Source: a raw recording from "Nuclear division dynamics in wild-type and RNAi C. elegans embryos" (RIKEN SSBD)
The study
A collection of 3D time-lapse DIC recordings of early C. elegans embryos, either wild type (N2) or with one gene silenced by RNAi, made to measure nuclear division dynamics.

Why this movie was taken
It is one recording of many and was not chosen for what it shows, so it may be uneventful. It films one embryo after RNAi of ucr-1 (F56D2.1); the record lists a second ucr-1 RNAi recording and several wild-type ones. The imaging is label-free DIC: there is no fluorescent marker, and grey levels reflect optical relief, not the amount of any molecule. The six panels are six focal planes of the same embryo, 3.5 µm apart, in reading order, so a nucleus can pass from one panel to the next; they are not six embryos. There are 180 frames, 40 s apart, from 0 to 119.3 min. Time zero is the start of recording; time since fertilisation is not recorded. Scale is 0.158 µm per pixel. Anterior is not marked. Each frame was shrunk and divided by its median brightness, so overall brightness changes over time cannot be read. 24 frames are missing from this copy and are black; these are gaps in the file, not events. No treatment is given during filming.

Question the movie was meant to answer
In an embryo with ucr-1 silenced, when and where do nuclei divide, if they do, and how do their number, position and timing compare with wild type?

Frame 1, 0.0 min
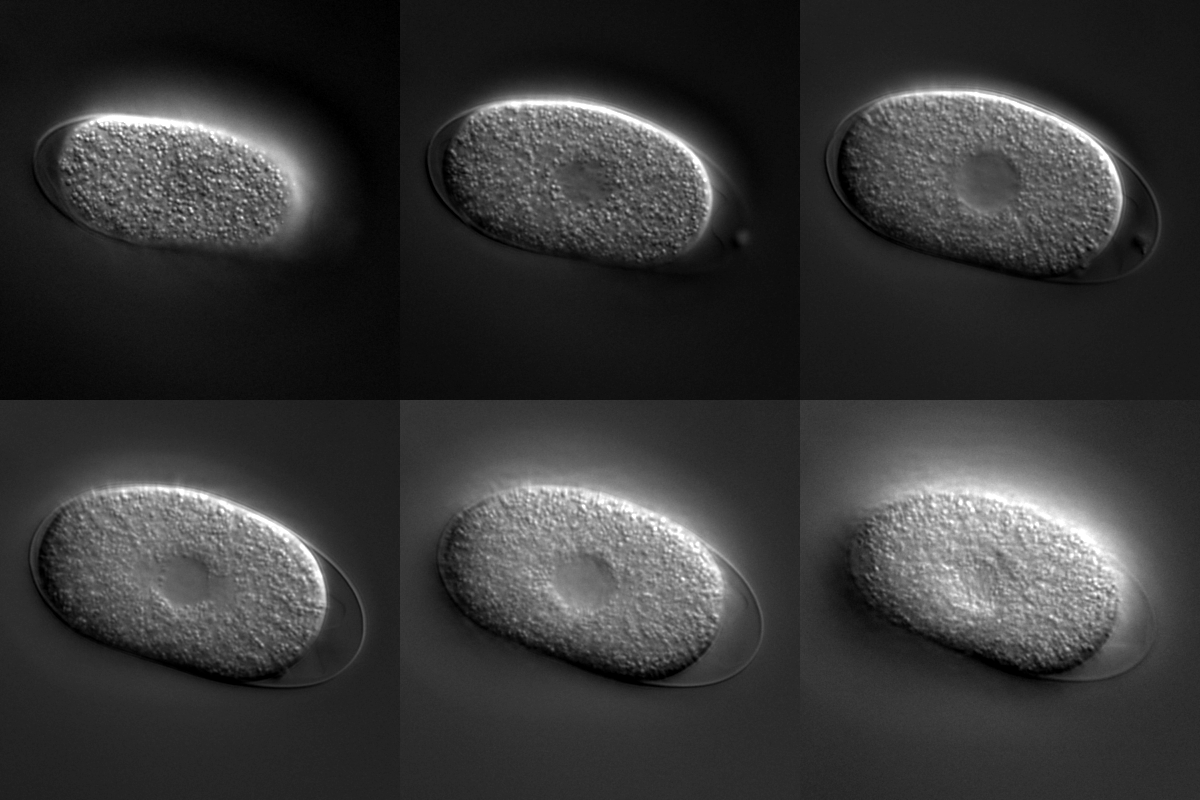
This is a one-cell C. elegans embryo before its first division. Yolk granules and other organelles fill the cytoplasm inside a clear eggshell. Normally sperm and egg pronuclei meet, move to the centre and rotate with their centrosomes. A spindle then forms along the long axis and, pulled from the cortex, shifts posteriorly, so the zygote divides into a larger anterior AB and a smaller posterior P1. AB then divides before P1.

ucr-1 encodes a core subunit of mitochondrial complex III. Its loss would be expected to limit respiration and ATP supply, so the recording probes whether nuclei still divide, and whether more slowly. Knockdown efficiency here is unknown.

Now the cell is undivided, with no furrow. A smooth, granule-free nuclear region lies near its middle across several focal planes, with a rounded outline still visible, so the nuclear envelope is probably intact. I cannot resolve two pronuclei; they may be apposed through the depth, making late centration before mitosis the likeliest stage. A small body in the wider gap at one end is probably a polar body, tentatively marking the anterior. Nothing here is clearly abnormal; timing must come from later frames.

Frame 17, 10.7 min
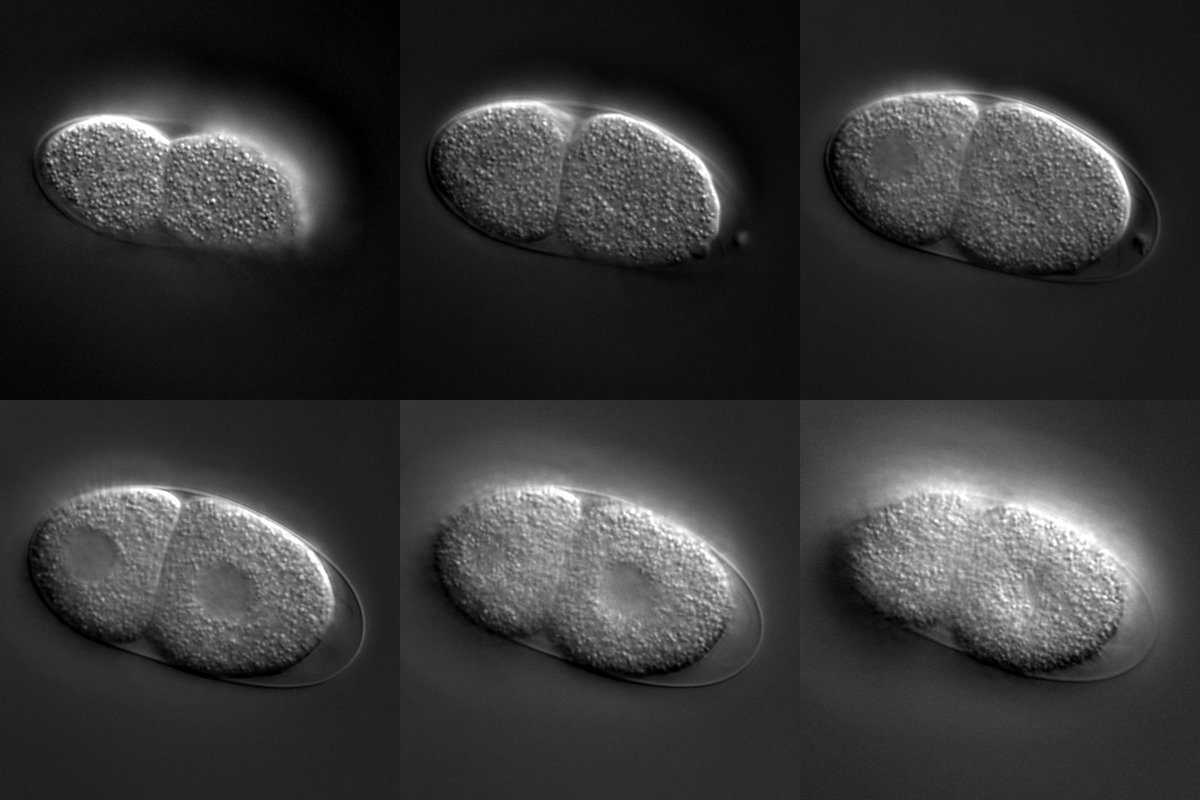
The zygote has completed its first mitosis and cytokinesis, and both daughters are now in interphase with re-formed nuclei. The round nucleus was already shrinking at 0.7 min, and by 2.0 min had given way to an elongated clear spindle region, so the envelope had broken down, supporting the late pre-mitotic stage proposed earlier. The spindle lengthened along the long axis through 2.7–3.3 min, consistent with anaphase. Furrows indented opposite margins by 4.0 min, had cut deeply by 5.3 min, and a complete-looking boundary separated two cells by 7.3 min.

The larger daughter lies on the polar-body side, strengthening that end as anterior: it is AB, and the smaller one is P1. Their unequal size fits posterior pulling on the spindle by cortical dynein, downstream of PAR polarity. Both nuclei have since swollen into smooth discs, P1's smaller, as chromatin decondenses and nuclear import proceeds.

Roughly two to three minutes pass from envelope breakdown to first furrowing, without visible stalling. ATP supply has evidently sufficed, perhaps because knockdown is partial or maternal mitochondria still function.

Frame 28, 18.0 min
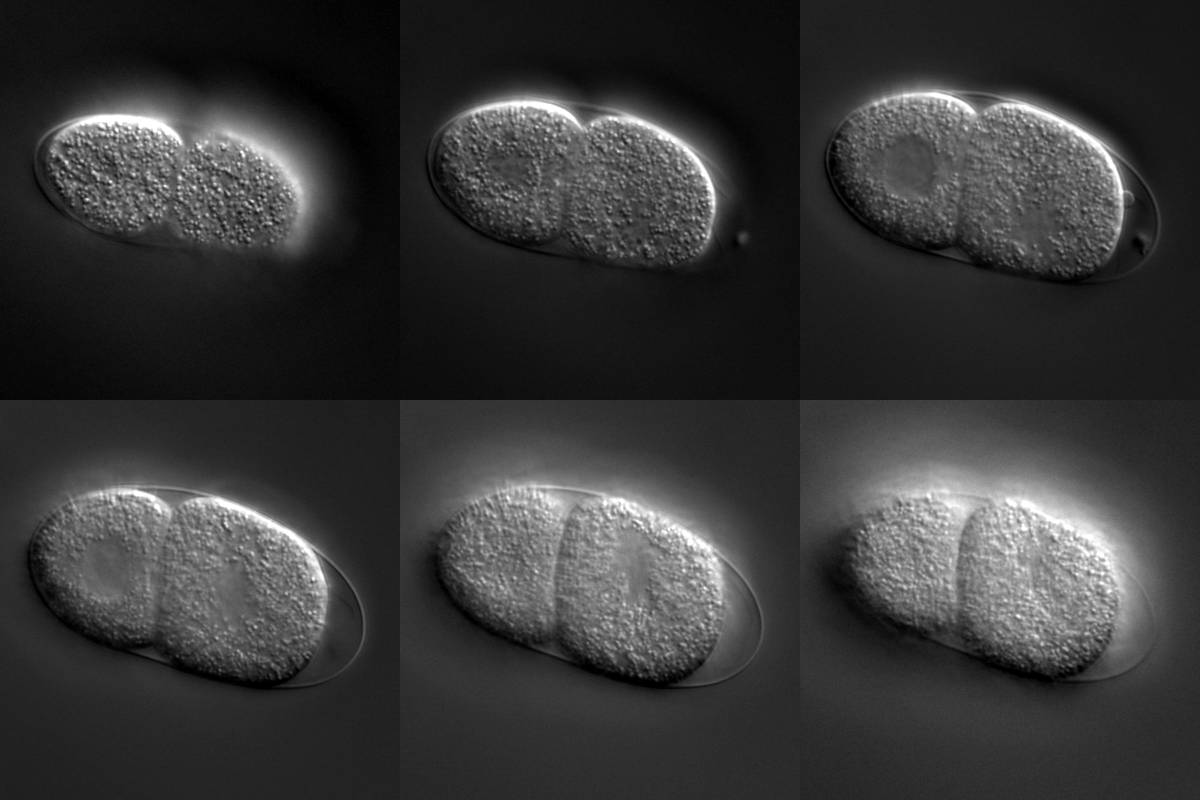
AB has entered mitosis ahead of P1. Its nucleus stayed a large, round disc until 14.7 min, became indistinct by 16.7 min, and by 18.0 min has given way to an irregular granule-free zone, so the envelope has probably broken down. That zone shifts from one flank of AB to the other through successive focal planes, suggesting a spindle lying across the long axis and tilted in depth, probably near metaphase or early anaphase. AB has broadened transversely, but I see no furrow.

P1's nucleus is still round and has swollen further, so P1 remains in interphase or prophase. In wild type, AB leads by about two minutes, because anterior PLK-1 enrichment speeds its entry and the replication checkpoint delays P1 more.

About 14 to 16 minutes separate the zygote's envelope breakdown from AB's, broadly like wild type, though temperature is unknown. Asynchrony persists after ucr-1 RNAi, with no obvious energy-related arrest.

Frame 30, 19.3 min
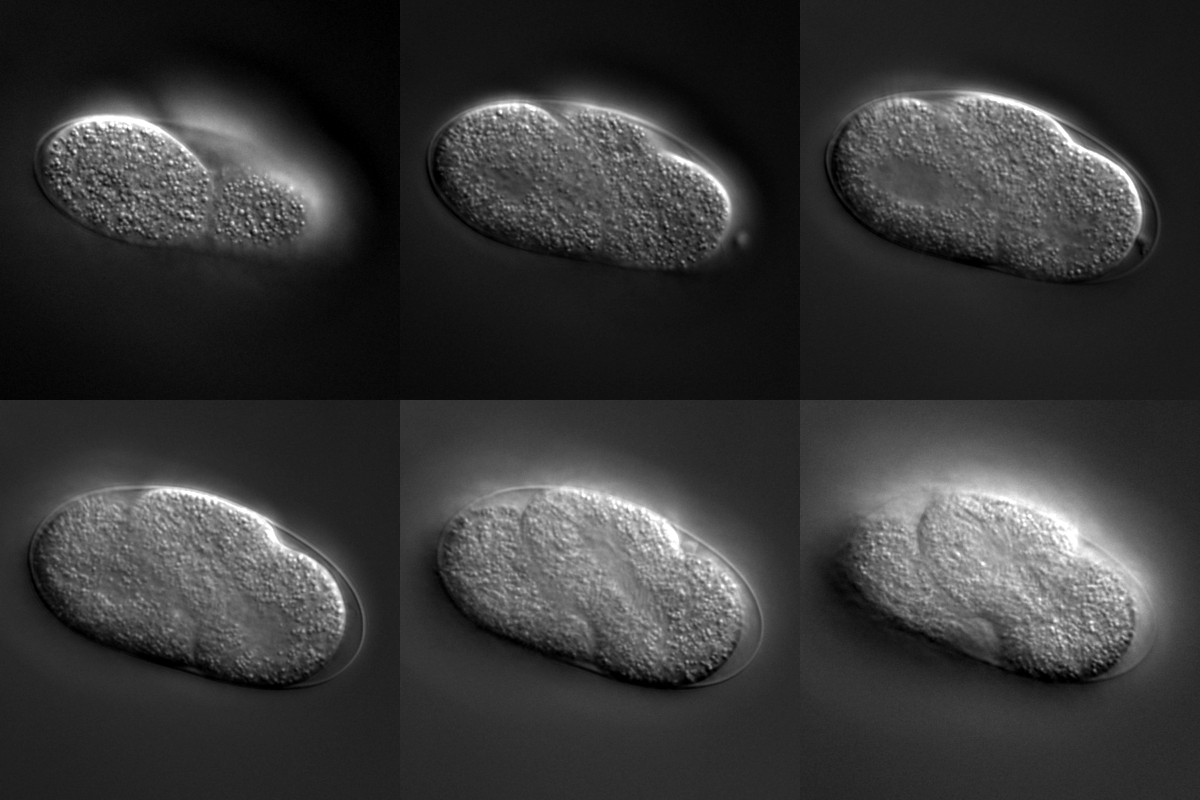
AB is now in anaphase and starting cytokinesis, while P1 has entered mitosis behind it. AB has lengthened obliquely, and its granule-free spindle region is drawn out between its two future daughters. A notch indents its outer margin through several focal planes, consistent with an actomyosin furrow, though separation looks incomplete. One half of AB advances into the anterior gap and the other slides over P1, slanting their boundary. In wild type, the elongating AB spindle skews like this within the confining eggshell, placing ABa anteriorly and ABp dorsally; these identities remain provisional here.

P1's round nucleus has become an indistinct clear zone stretched along the long axis, so its envelope has probably broken down. That orientation fits the rotation, driven by cortical dynein, that normally prepares P1's unequal division, although I cannot resolve the centrosomes. P1 lags AB by roughly one to three minutes, close to wild type [PMC7859328]. AB furrows about 15–16 minutes after the zygote, against about 13–14 minutes in wild-type recordings of the same collection: a small excess that temperature alone could cause.

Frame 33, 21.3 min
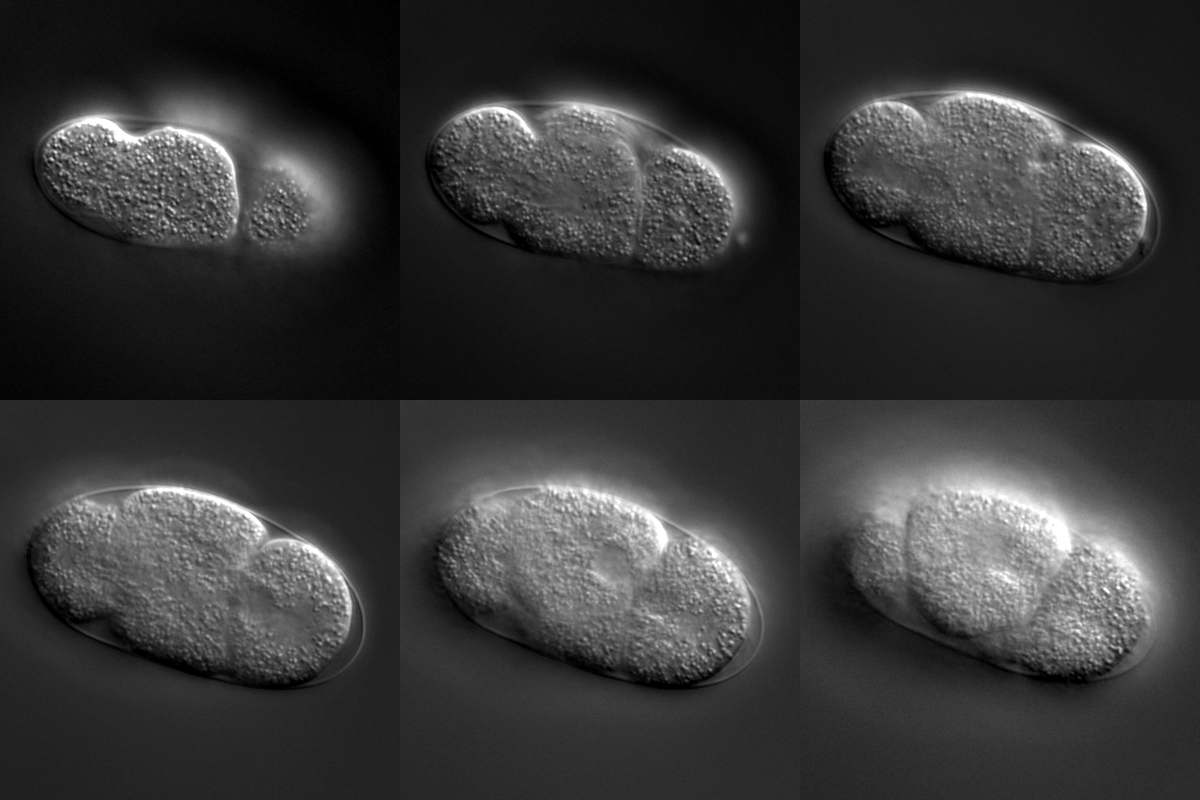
P1 is now dividing while AB finishes, taking the embryo toward four cells. By 20.7 min the boundary between AB's daughters looked complete. Each now holds a compact granule-free area in its own focal planes, probably a nucleus re-forming after mitosis. They remain provisionally ABa, at the anterior end, and ABp, overlying the middle of the embryo.

P1's clear spindle region lengthened along the long axis through 20.0–20.7 min, consistent with anaphase. By 21.3 min a furrow cuts in from opposite sides, nearer the posterior end, though ingression is incomplete. The larger prospective EMS presses against ABa, leaving a smaller posterior P2. This axial, unequal cleavage supports the earlier inference of spindle rotation; PAR-dependent cortical pulling probably displaced the spindle posteriorly. P1's advance and ABp's position overhead suggest the usual rhomboid packing within the eggshell.

P1's visible furrow follows AB's by about two minutes, close to wild type elsewhere. Polarity, spindle orientation and cytokinesis therefore show no evident defect after ucr-1 RNAi.

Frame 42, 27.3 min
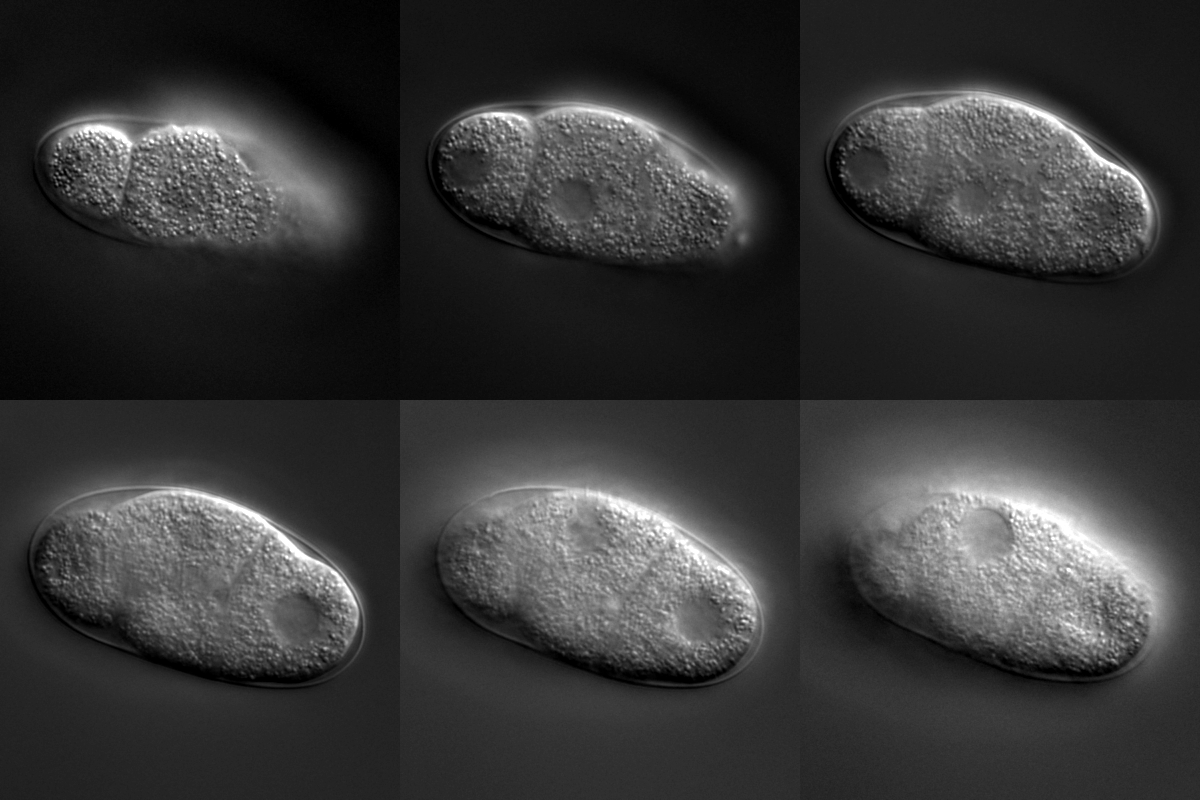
The embryo has reached four cells, and all four nuclei have re-formed and are growing in interphase. P1's furrow finished quickly: a continuous boundary separates small P2 from EMS by 22.7 min. ABa and ABp show round, smooth nuclei by about 23–24 min, and those of EMS and P2 are distinct by 25.3 min. This order preserves AB's earlier division. All four are now clear discs in different focal planes, as expected when import expands nuclei around decondensing chromatin.

The cells have also relaxed from mitotic rounding and pressed together. EMS spreads toward ABa, and the clefts between cells become shallower, probably as cortical tension falls and adhesion widens their contacts.

ABp lies over EMS in depth and appears to abut P2, supporting rhomboid packing. In wild type, P2 signals through Notch to ABp and through Wnt to EMS across such contacts; neither pathway is visible here. One nucleus per cell suggests successful segregation, with no evident ucr-1 RNAi defect so far.

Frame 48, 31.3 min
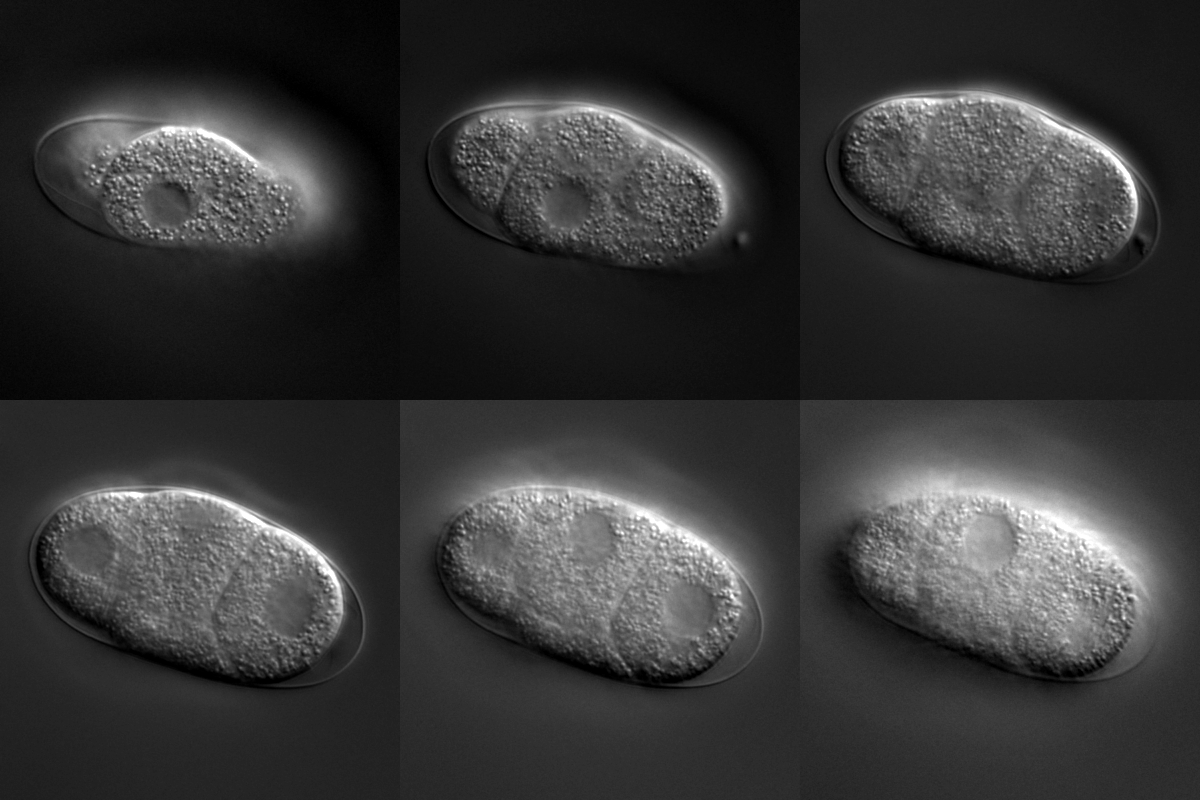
The four cells are still in interphase and are repacking inside the eggshell. P2 sinks away from the face that EMS now occupies. Its nucleus drops from the second and third focal planes to the fourth and fifth, while the EMS nucleus rises into the first. The shift is gradual and the ABp nucleus moves only slightly the other way, so P2 is probably sliding between its neighbours, perhaps with some rolling or tilting of the whole embryo. P2's boundary with ABp is now clearer, consistent with the contact needed for Notch signalling, which itself is not visible.

ABa has drawn back from the anterior pole, exposing a small body, probably the polar body, in the widening gap. Rising adhesion and cortical tension could compact the cells this way.

All four nuclei remain round and sharply bounded, and EMS's and P2's have enlarged, so no envelope has broken down. About 12 minutes after AB's anaphase, this interphase gives no evidence of a ucr-1 RNAi delay.

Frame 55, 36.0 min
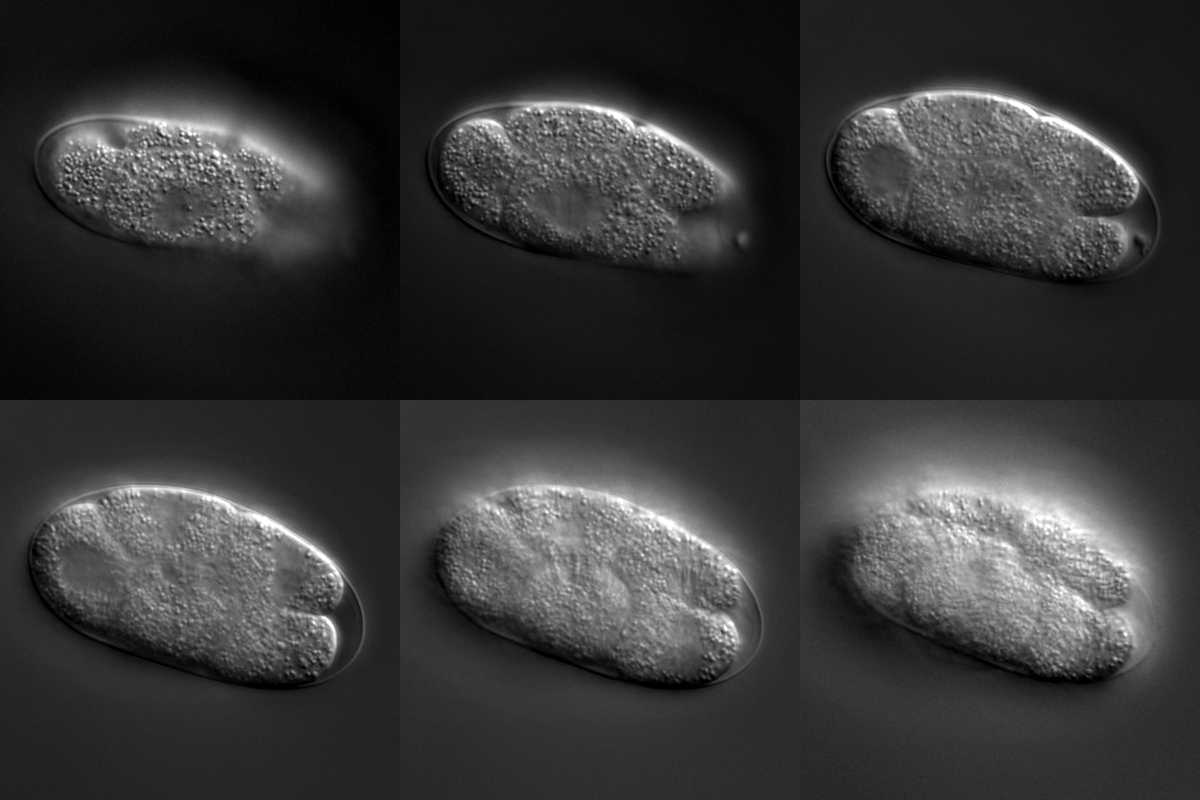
ABa and ABp have divided nearly together, while EMS is only now entering mitosis and P2 stays in interphase or early prophase. The ABa and ABp nuclei faded by about 32.7–33.3 min, consistent with envelope breakdown. ABa's anterior margin was indented by 34.7 min, and a deep cleft now separates two lobes. In the deepest plane a lengthwise groove has appeared over ABp, probably its furrow, though completion is unclear.

Both cleavages place daughters on either side of the long axis. With EMS on one focal face and ABp on the other, that axis is probably left–right, as in wild type. The chiral tilt cannot be judged, because the direction of viewing is unknown.

EMS's nucleus, sharp at 34.7 min, has become irregular, whereas P2's remains a smooth disc. AB daughters lead, then EMS, then P2: the wild-type order. About 15–16 minutes separate successive AB-lineage furrows, at or just above the 13.6–15.4 minutes of four wild-type recordings of the same collection, so any ucr-1 RNAi slowing is slight.

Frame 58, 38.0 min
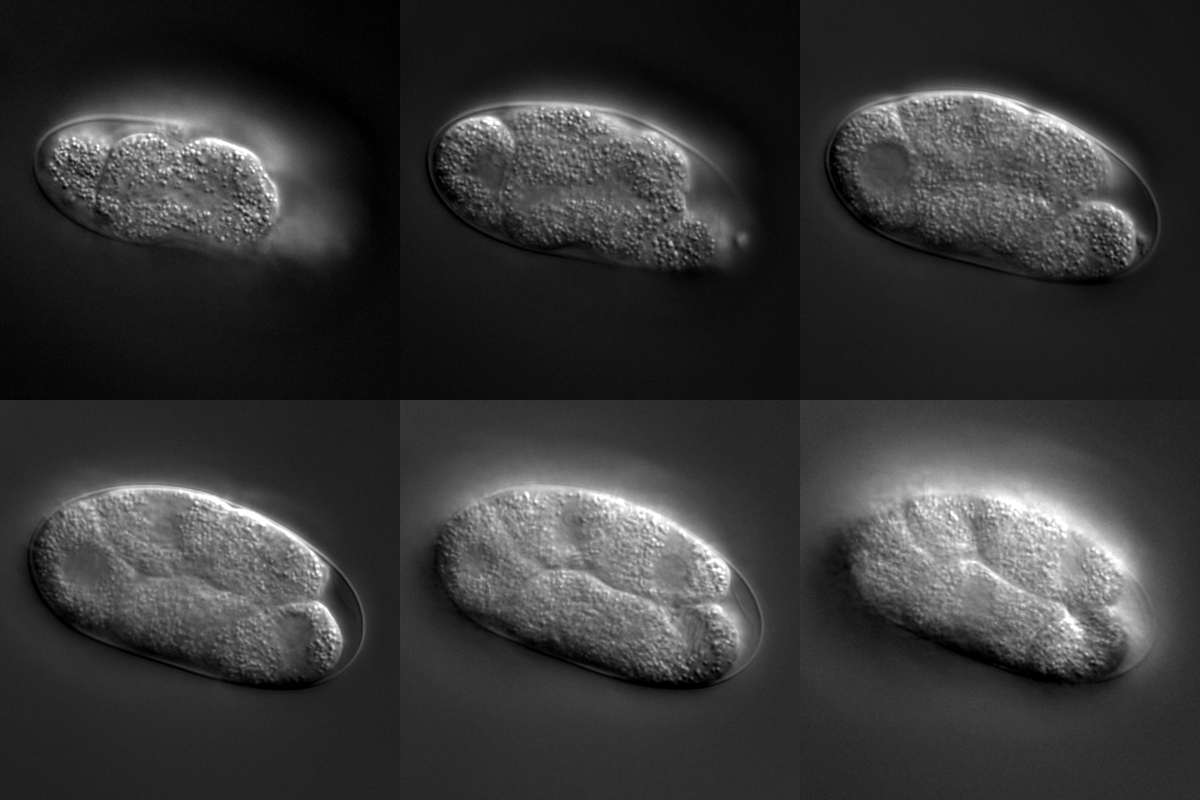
EMS is now dividing along the long axis, while P2 waits. By 36.7 min EMS had rounded up against its neighbours, and its granule-free centre was drawn out lengthwise, so its envelope has probably broken down around a spindle. That zone lengthened through 37.3 min, consistent with anaphase. At 38.0 min EMS has two lobes with a shallow notch between them, probably the start of a furrow that will separate MS from E. In wild type, Wnt and Src signalling from P2 helps align this spindle; here only the orientation is visible.

The AB daughters have finished dividing: continuous boundaries now separate four cells in the deeper planes, and round nuclei are re-forming in some. Cells on one side sit farther anterior, so an ABa daughter meets the opposite ABp daughter diagonally. This resembles the wild-type chiral skew, though its handedness remains unconfirmed.

P2 keeps a smooth, round nucleus. EMS furrows roughly three minutes after ABa, close to wild type elsewhere, with no obvious ucr-1 RNAi delay.

